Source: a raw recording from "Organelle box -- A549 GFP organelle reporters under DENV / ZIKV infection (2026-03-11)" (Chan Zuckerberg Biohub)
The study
Live human A549 lung adenocarcinoma cells, each well carrying one of six GFP-tagged organelle markers, were imaged in 3D every 6 h on a spinning-disk confocal, either uninfected (two replicate wells) or with Dengue or Zika virus.

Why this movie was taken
It is one of nine fields with this marker from Zika well D4, made so that organelles can be compared across conditions; it was not chosen for what it shows and may be uneventful. Left: GFP-tagged RPL36, a ribosome marker, as a maximum projection that may not span the cells' whole depth (gamma 0.7; the brightest parts can saturate). Right: one plane of label-free phase reconstructed from brightfield. 0.353 µm per pixel. Four frames, at 0, 6, 12 and 18 h after the first; filming began a few hours after virus was added, exact delay and dose not given. No channel reports which cells are infected. Cells can move, divide or detach unseen between frames. Bleaching, drift and focus are uncorrected. Fields of one well may overlap and are not independent replicates.

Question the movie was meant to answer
In a well given Zika virus, do the RPL36 signal's distribution or brightness, or the cells' shape and number, change over 18 h, and does any change differ from uninfected wells?

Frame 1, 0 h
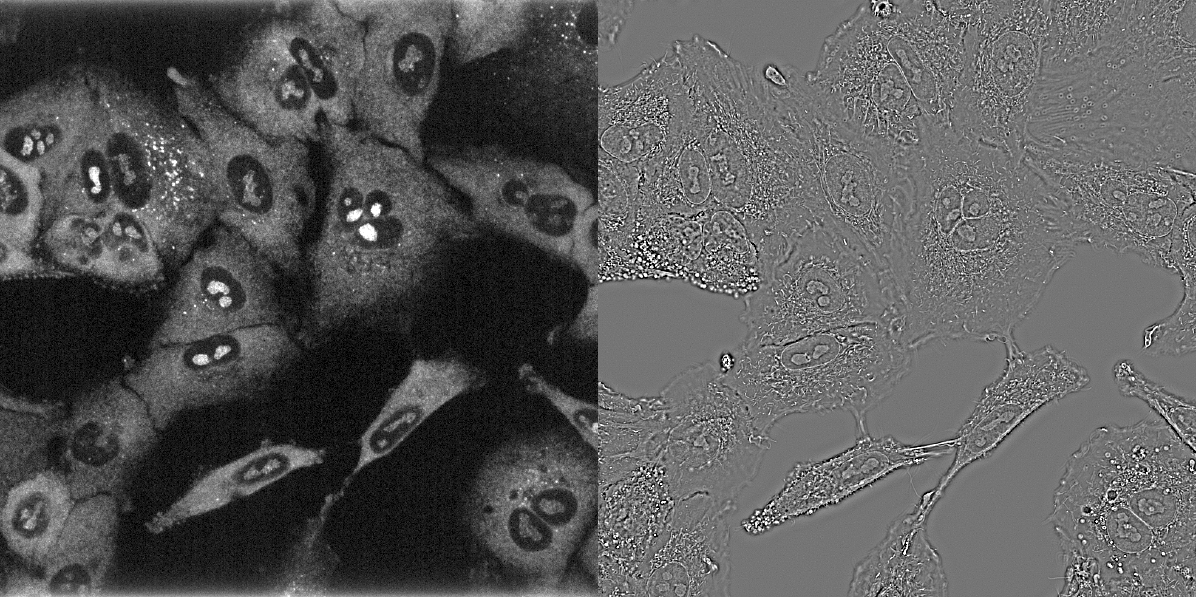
These A549 cells are running the ribosome assembly line that RPL36-GFP marks. RPL36 is a protein of the large (60S) subunit. It is made in the cytoplasm, imported into the nucleus, built into pre-60S particles in the nucleolus, then exported to join translating ribosomes. All three compartments show here: nucleoli are bright, the nucleoplasm is dark because little RPL36 lingers there, and the cytoplasm is filled with a diffuse haze, presumably mostly mature subunits.

Zika's positive-strand RNA genome must be translated by these host ribosomes, at the ER, where the virus also builds its replication sites. The experiment asks whether that demand, or the cell's stress response, alters ribosome production, distribution or cell survival.

At this point most cells are flat, well spread and touching neighbours, with open gaps between patches; a few are spindle-shaped. Nucleolar signal differs strongly even between adjacent nuclei, probably reflecting differences in reporter level or ribosome production. Some cells have paired or lobed nuclei. Several carry RPL36-bright cytoplasmic puncta, most densely in one cell of the left-hand patch, possibly lysosomes or reporter aggregates. Small RPL36-poor bodies also lie beside the paired nuclei of one large cell, and the free edge of one compact cell is already beaded with small blebs. Puncta, small inclusions and marginal blebs therefore belong to the starting state. With virus already present for hours but no infection marker or earlier frame, none of this variation can be assigned to Zika.

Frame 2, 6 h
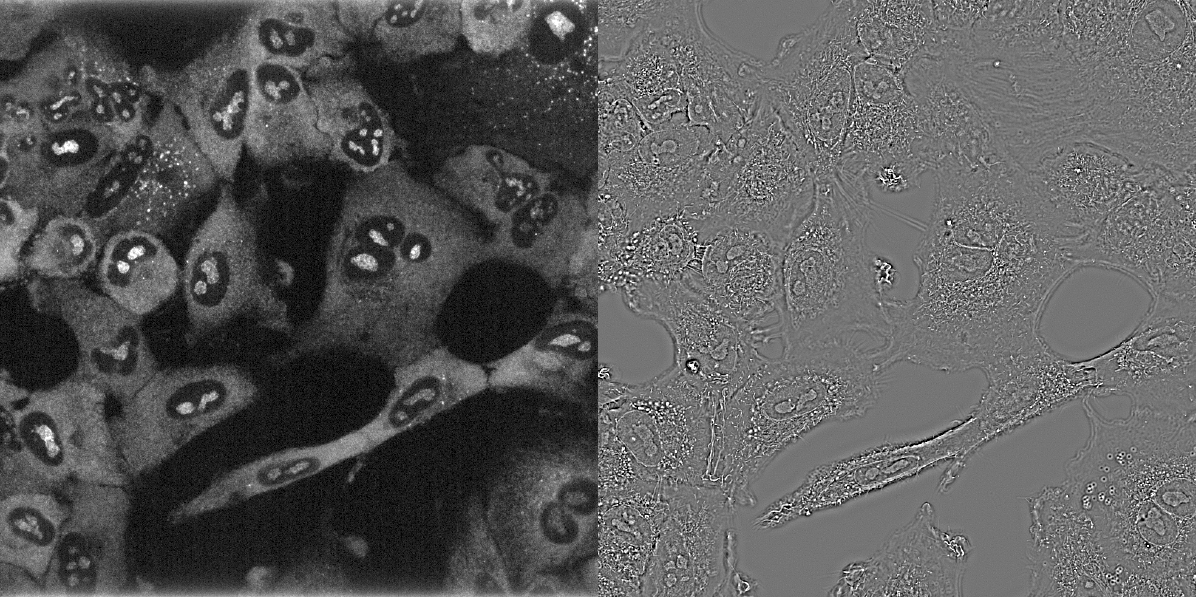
The A549 cells are migrating and rebuilding their contacts while two of them reorganise their cytoplasm. Two cells that shared a long border in the patch centre have probably crawled or pulled apart, and spindle-shaped cells now join end to end. Smooth, concave cell edges around a nearby gap suggest actomyosin tension between adhesions.

Two compact, rounded cells now lie beside the patch. In the clearer one, the nucleus has become a crescent wrapped around a dense, granular mass of cytoplasm that still contains RPL36; the other has a similar but weaker curve. Intact nuclei and nucleoli argue against mitosis. In other work, Zika gathers the ER into a compartment beside the nucleus, which becomes concave and bean-shaped, in about a quarter of infected cells by 12 h and most by 24 h [PMC8699624]. An early viral compartment is therefore possible, but a crowded centrosome, Golgi and ER region in a rounded cell could bend a nucleus too.

Elsewhere the ribosome pathway looks unchanged: RPL36 fills the nucleoli, is sparse in the nucleoplasm and is spread through the cytoplasm, which argues against widespread nucleolar disruption so far. A small RPL36-positive body in a gap may be a shed cell fragment from ordinary turnover or damage. The cell with the densest puncta appears to retain them, so they are not a new response. Nothing here is specific to Zika.

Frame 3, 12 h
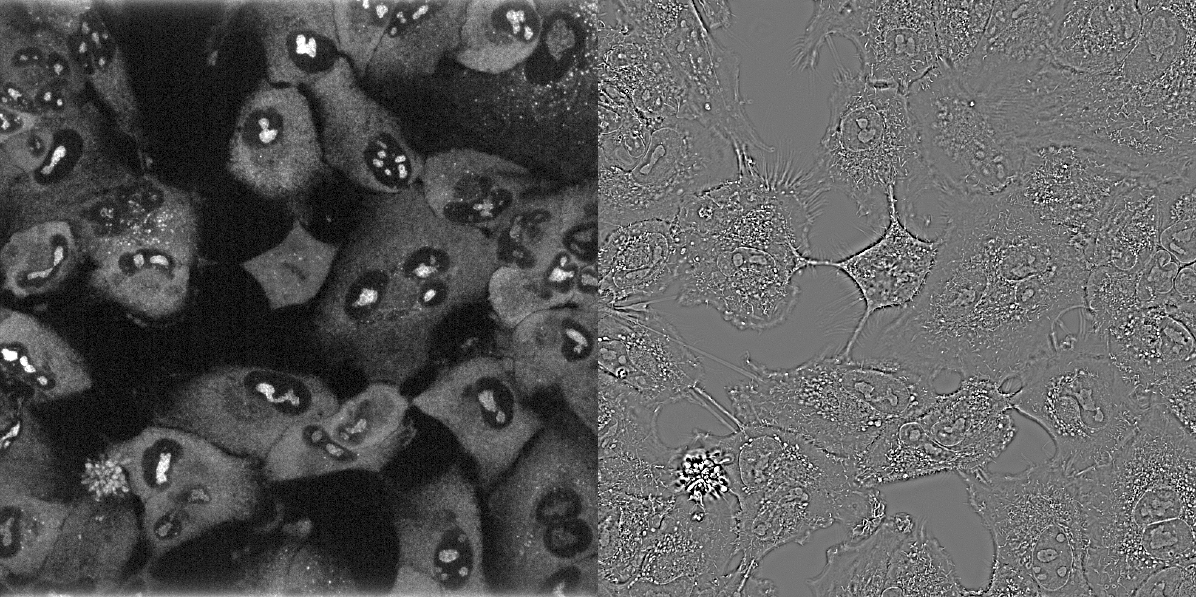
The A549 sheet keeps remodelling, and one cell has now probably died by apoptosis. Near the lower patch, a compact cluster of RPL36-containing blebs without a recognisable nucleus suggests caspase-driven breakup. Zika can trigger this, but so can ordinary culture turnover.

A small polygonal cell hangs from its neighbours by thin tethers and shows no nucleoli, only a thin RPL36-poor bar about its centre. This is most likely a mitotic cell whose chromosome plate excludes ribosomes, with nucleoli dismantled for division. An uninfected well contains cells with a similar angular outline, no nucleoli and a faint RPL36-poor centre, so the shape does not require an injured or anucleate fragment.

Migrating cells have closed the round gap and broken up the spindle chain. The two compact cells seen at 6 h can probably still be recognised, one now spread against the punctate cell and one at the edge of the field. Both keep nucleoli, and both nuclei curve around a granular cytoplasmic mass, most deeply in the cell at the edge, so the arrangement has lasted and strengthened while the first cell spread out again. That makes rounding or crowding alone a weaker explanation and fits the one-sided clustering of replication vesicles that Zika causes in A549 cells [PMC13288479], though nothing here marks virus. Nucleoli stay bright in most cells, so no general collapse of ribosome assembly is visible.

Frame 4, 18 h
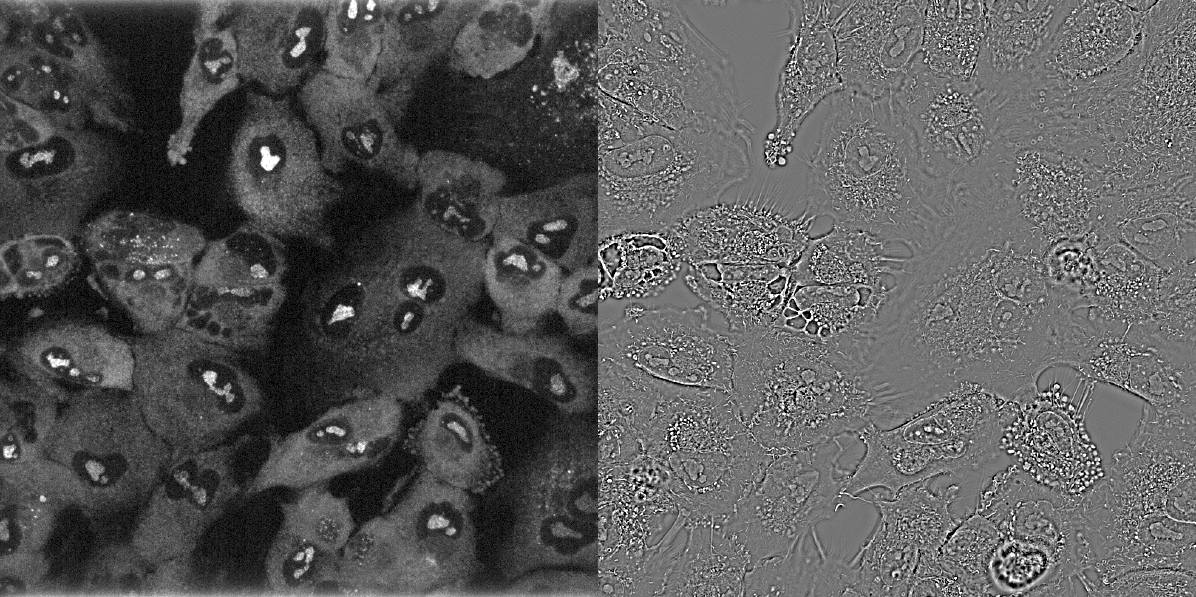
Several neighbouring A549 cells are filling with vacuoles in a way that resembles Zika's cytopathic effect. Large, smooth-walled compartments that exclude RPL36, and therefore ribosome-rich cytosol, flank the curved nucleus of the cell pressed against the punctate cell. They also fill its rounded neighbour at the field edge and one member of an adjacent pair. The first two are probably the cells whose nuclei were already bent around granular masses; the punctate cell shows no such clear compartments. In other work, Zika swells the ER into vacuoles before a paraptosis-like death [PMC6971992]; swollen endosomes or general stress remain possible. Both cells of the pair also have nuclei displaced by granular masses, possibly viral replication zones.

That pair lies about 20 µm from where the tethered mitotic cell was, so it may be that cell's daughters, though migration could also explain it. Division certainly continues elsewhere: two adjacent cells have small nuclei dotted with many fine RPL36 foci instead of large nucleoli, as expected when nucleoli reassemble just after mitosis.

The apoptotic cluster has left its site; a blurred remnant nearby may be its debris. Another cell has retracted and is covered in blebs but keeps its nucleolus, and its nucleus too bends around a granular mass. Two blurred, refractile bodies above the sheet are probably detached or dying cells. Nucleoli persist in the vacuolated cells, so cytoplasmic damage appears without nucleolar collapse. Comparable vacuoles appear in two other fields of this Zika well but not in three fields from two uninfected wells, which makes a virus effect likely without proving that these cells are infected.

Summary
These A549 cells build large ribosomal subunits in nucleoli and export them to the cytoplasm, where Zika must borrow ribosomes to translate its RNA. RPL36-GFP marks both pools and kept the same basic layout from 0 to 18 h: bright nucleoli, sparse nucleoplasm and a diffuse cytoplasmic signal. Ribosome assembly therefore showed no general collapse.

The cells themselves changed more. By 6 h they had migrated and rebuilt contacts, and two compact cells had nuclei bent around granular cytoplasmic masses. At 12 h the bending persisted, one cell had broken into RPL36-containing blebs, probably by apoptosis, and a tethered cell without nucleoli was probably in mitosis. By 18 h smooth-walled vacuoles had opened in the two cells with bent nuclei and in a nearby cell, while nucleoli persisted. Another cell had retracted under a coat of blebs, and a pair of newly formed daughter nuclei showed that division continued. The sequence of juxtanuclear mass, bent nucleus and vacuoles resembles Zika's cytopathic effect, but no signal identifies infected cells.

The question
RPL36's overall distribution is retained in all four frames. The clear local change is its exclusion from large cytoplasmic vacuoles at 18 h; only small RPL36-poor inclusions were present at 0 h. Typical cytoplasmic signal fell by about a fifth over 18 h, but it also fell by roughly 6 to 17% in three uninfected fields, and nucleolar brightness showed no consistent trend, so no Zika-specific brightness change is established given bleaching, focus and saturation. The field does not empty: the area covered by RPL36-labelled cells rose from about 53% to 61%. It rose more in the uninfected fields (from about 39–43% to 56–67%), but those began emptier, so slower growth cannot be claimed.

Shape does seem to differ. Vacuolated cells and bleb clusters occur in all three fields examined from this Zika well, and comparable vacuolation appears in none of three fields from two uninfected wells. Blebbed cell edges and mildly indented nuclei occur without virus and are not diagnostic. With one Zika well, few fields and no infection marker, this supports but does not prove that Zika causes the vacuoles.

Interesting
1. Nuclear bending around a granular mass, visible at 6 h, came before obvious vacuoles at 18 h in what are probably the same two cells. In other work Zika's ER-derived compartment makes the adjacent nucleus concave [PMC8699624], so a growing replication zone could indent the nucleus before the ER swells. Confidence is moderate for the order and low to moderate for the cause. Live ER imaging at shorter intervals, followed by staining for viral envelope protein and double-stranded RNA, would test it, with uninfected cells as controls.

2. Vacuolated cells cluster beside one another. This could reflect local viral spread, shared lineage or crowding. The clustering is visible, but its explanation is uncertain. Lineage tracking with a live infection reporter, plus spatial statistics across infected and uninfected fields, would separate these.

3. The large central cell appears to keep three nuclei throughout, about 9–12 µm apart at 0 h; by 18 h one lies 24–28 µm from the other two, which remain about 12 µm apart. Each has nucleoli. Failed cytokinesis or fusion may have produced the cell before filming, and cytoskeletal forces may then have repositioned its nuclei. Confidence is moderate for multinucleation and low for origin. Membrane and DNA labels in 3D would distinguish separate nuclei from connected lobes; earlier, faster imaging would show their origin.

